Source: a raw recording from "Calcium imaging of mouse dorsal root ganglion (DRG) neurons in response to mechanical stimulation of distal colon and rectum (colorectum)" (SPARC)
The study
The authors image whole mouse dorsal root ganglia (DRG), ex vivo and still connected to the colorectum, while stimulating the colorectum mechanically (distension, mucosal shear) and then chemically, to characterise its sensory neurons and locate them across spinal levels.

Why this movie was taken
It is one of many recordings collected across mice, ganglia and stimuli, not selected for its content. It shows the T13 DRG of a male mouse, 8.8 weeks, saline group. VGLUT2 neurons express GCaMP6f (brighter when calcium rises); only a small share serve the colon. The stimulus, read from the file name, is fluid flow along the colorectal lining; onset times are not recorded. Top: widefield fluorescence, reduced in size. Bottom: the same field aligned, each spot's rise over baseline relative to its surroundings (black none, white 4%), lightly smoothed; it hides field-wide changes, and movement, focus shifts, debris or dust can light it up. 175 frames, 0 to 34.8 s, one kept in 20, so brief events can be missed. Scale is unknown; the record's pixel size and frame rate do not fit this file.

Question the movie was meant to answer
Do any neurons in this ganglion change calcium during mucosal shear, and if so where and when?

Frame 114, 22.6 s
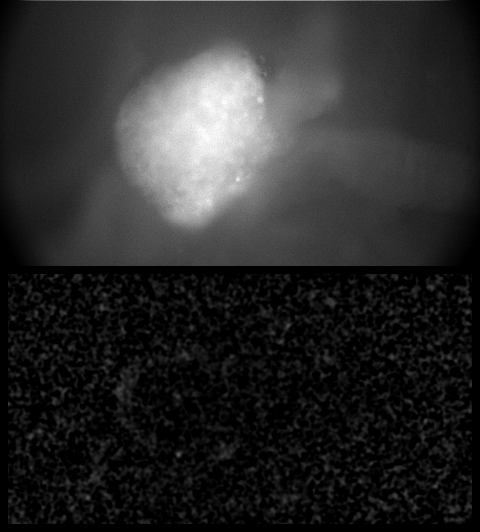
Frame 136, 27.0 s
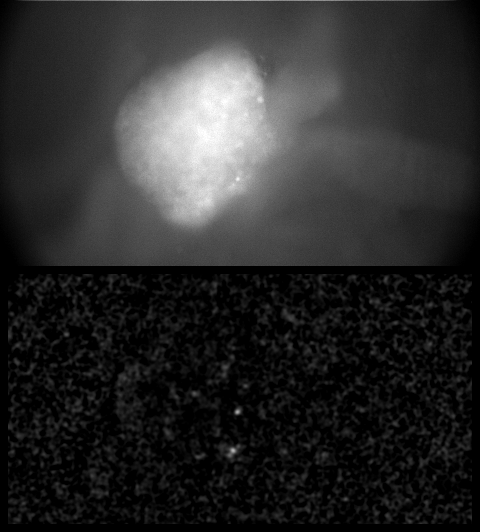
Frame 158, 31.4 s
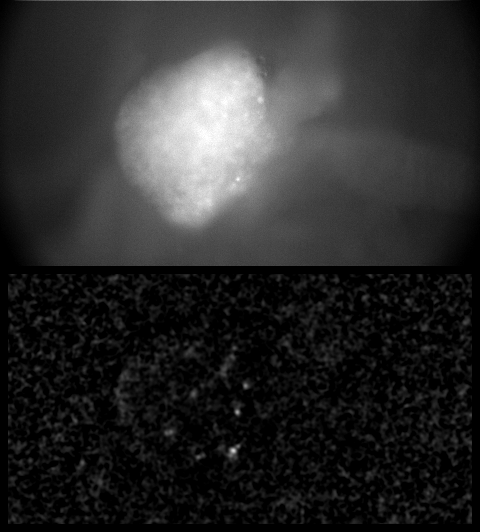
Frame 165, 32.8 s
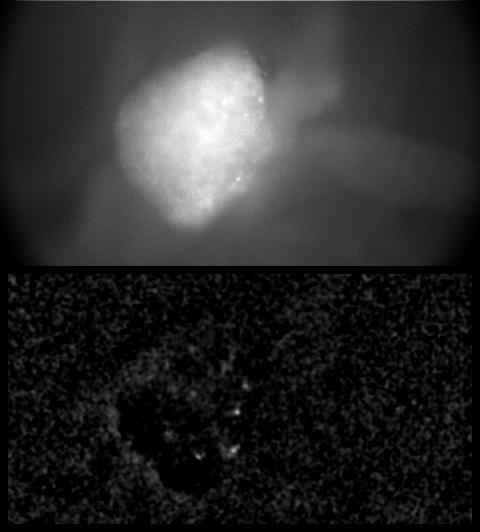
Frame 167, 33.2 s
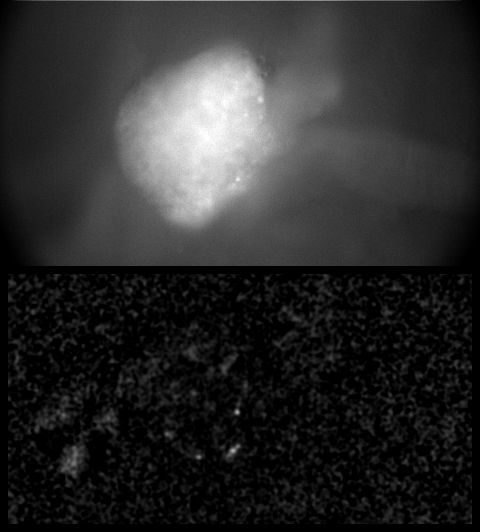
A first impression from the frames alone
A staggered group of sites brightens, holds for about 8 to 10 s, and mostly fades together. Seen: from about 22.5 to 26 s several separate points rise by 1 to 3% in sequence, hold, and most weaken at 33.6 to 34.6 s, with few matching dark points and no visible shift of the ganglion. According to the notes, the same places brightened in nearly the same order in another shear recording and did not in two distension recordings. Inference: either a small set of slowly adapting afferents recruited by flow, or a tissue movement that flow repeats. This is the best candidate for a stimulus-linked response, but weak, slow, near-synchronous rises are also typical of a small axial shift.

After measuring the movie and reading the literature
A group of spots brightens late during flow
In one mouse ganglion, about a dozen small spots brightened late in both of two recordings of fluid flow through the colon, in a similar order each time, and in neither of two recordings thought to show stretching of the colon; the cause is untested.

Stated first: the stimulus times, the colonic origin of these cells and the need for spikes cannot be tested with these files.

When fluid runs along the lining of the colon, some sensory neurons should respond. In this T13 ganglion a set of small spots does brighten, but late. In the unprocessed fluorescence eight chosen sites rise by 0.7 to 3.7%, two of them weakly, and seven reach half height at 23.4-26.8 s. Alternate-frame halves agree, so neither the processed panel nor averaging made them; keeping one frame in 20 could hide spikes but not create a ten-second plateau. The group mean is near zero to 20 s, 2.2% at 28-32 s, and still 55% of that when the file ends, so 'mostly fades' is too strong.

A small focus change was the main worry. Twelve peaks exceed +1% and one falls below -1%, though at 0.6% the split is only 32 to 16. Tissue around the seven sites tested moved no more than random patches. Static contrast explains 2% of the map, but a weak synthetic sharpening also gives a low figure; more telling is that such sharpening barely changes these sites. Sharpness does drift upward late in both shear movies, which counts against my reading; in the second the spots fade while it still rises.

In the second shear recording, at another focal plane, all 12 sites are positive, four individually above the 99% limit, with a group mean of 0.75% against a chance limit of 0.30%; both probable distension recordings are flat in every window. The two shear files are separate trials: movement begins together but another cell fires six seconds apart. Onset order correlates at 0.95 over eight sites, 0.90 over thirteen and 0.81 over the seven largest, beyond a model in which all sites share one time course. Still, its bootstrap range is wide (0.33-0.96), and the second trial leads by a variable amount, -0.7 to 6.0 s.

Movement suggests flow from about 4.8 to 31.6 s; on that inference the lag is about 15-22 s. The best reading is a delayed, sustained calcium rise in a small set of neurons, possibly colonic afferents, to something that builds up during flow. Nerve traction, spontaneous activity, trial order and non-neuronal sources remain possible, and 'slowly adapting' is not shown.

Cells responding to shear and not distension are known (PMC7991386, PMC6513768). What I did not find is the late onset, plateau and repeated order. Two shear movies from other ganglia lacked it, one being uninformative. The claim covers one ganglion and two trials.

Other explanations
Not mutually exclusive.
1. Focus step or local warp (~6%). For: sharpness drifts up late in both shear movies. Against: no local displacement at 7 of 7 sites in the main movie, sites barely move under synthetic sharpening, same sign in two focal planes, and the group falls while sharpness keeps rising in the second movie. One site (193,127... sixth listed) region in that second movie did shift 0.23 px, beside a strongly firing cell.
2. Real calcium from traction on nerve or ganglion, not colonic endings (~15%). For: shear moves tissue throughout. Against: main-movie motion has subsided when sites rise; in the second movie motion continues, so this does not generalise.
3. Spontaneous or slow activity unrelated to flow (~15%). For: other cells fire before inferred flow onset; only two trials. Against: similar late timing and order in 2 of 2.
4. Ordinary mucosal afferents following flow pulses (~5%): should start with flow; these do not.
5. Axonal or non-neuronal sources (~12%). For: some sites are paired or elongated. Against: VGLUT2-driven reporter.
6. Trial order or slow preparation change rather than stimulus type (~8%): file numbering puts shear second in each pair; not excluded, though the rise is within the trial.

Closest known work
Nearest opened: PMC7991386 (passages). Same: preparation, flow, and cells responding to shear but not distension. Differs: shear activity described as spikes below 2 Hz. Left as new: the late onset, plateau and repeated order, in one ganglion. PMC6513768 (opened, passages): 791 lumbosacral neurons, shear likened to fine stroking, 29% mucosal in L6; also says summed fluorescence can stand for firing above 4 Hz, so a plateau is not itself unusual. Differs: lumbosacral ganglia, no late recruitment in the passages read. PMC10105732 and PMC6340920 (not opened, seen): mucosal mechanosensing and serotonin, a lead only.

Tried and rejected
Focus, lateral and plane-difference regression and local patch displacement: not the main cause. One trial seen by two cameras: rejected. Processing or averaging: rises are in the unprocessed top panel and in both alternate-frame halves. Excerpting (1 in 20 frames) cannot create a 10-s plateau but could hide spikes and brief onsets. Common flicker in plateau: mean pair correlation 0.03. Order from one shared time course plus noise: rejected. Amplitude or position setting order: no. Some Gaussian fits in the second movie failed; only 4 were usable there, of which the weakest site is less clear. Extension to L2 and L6: not found.

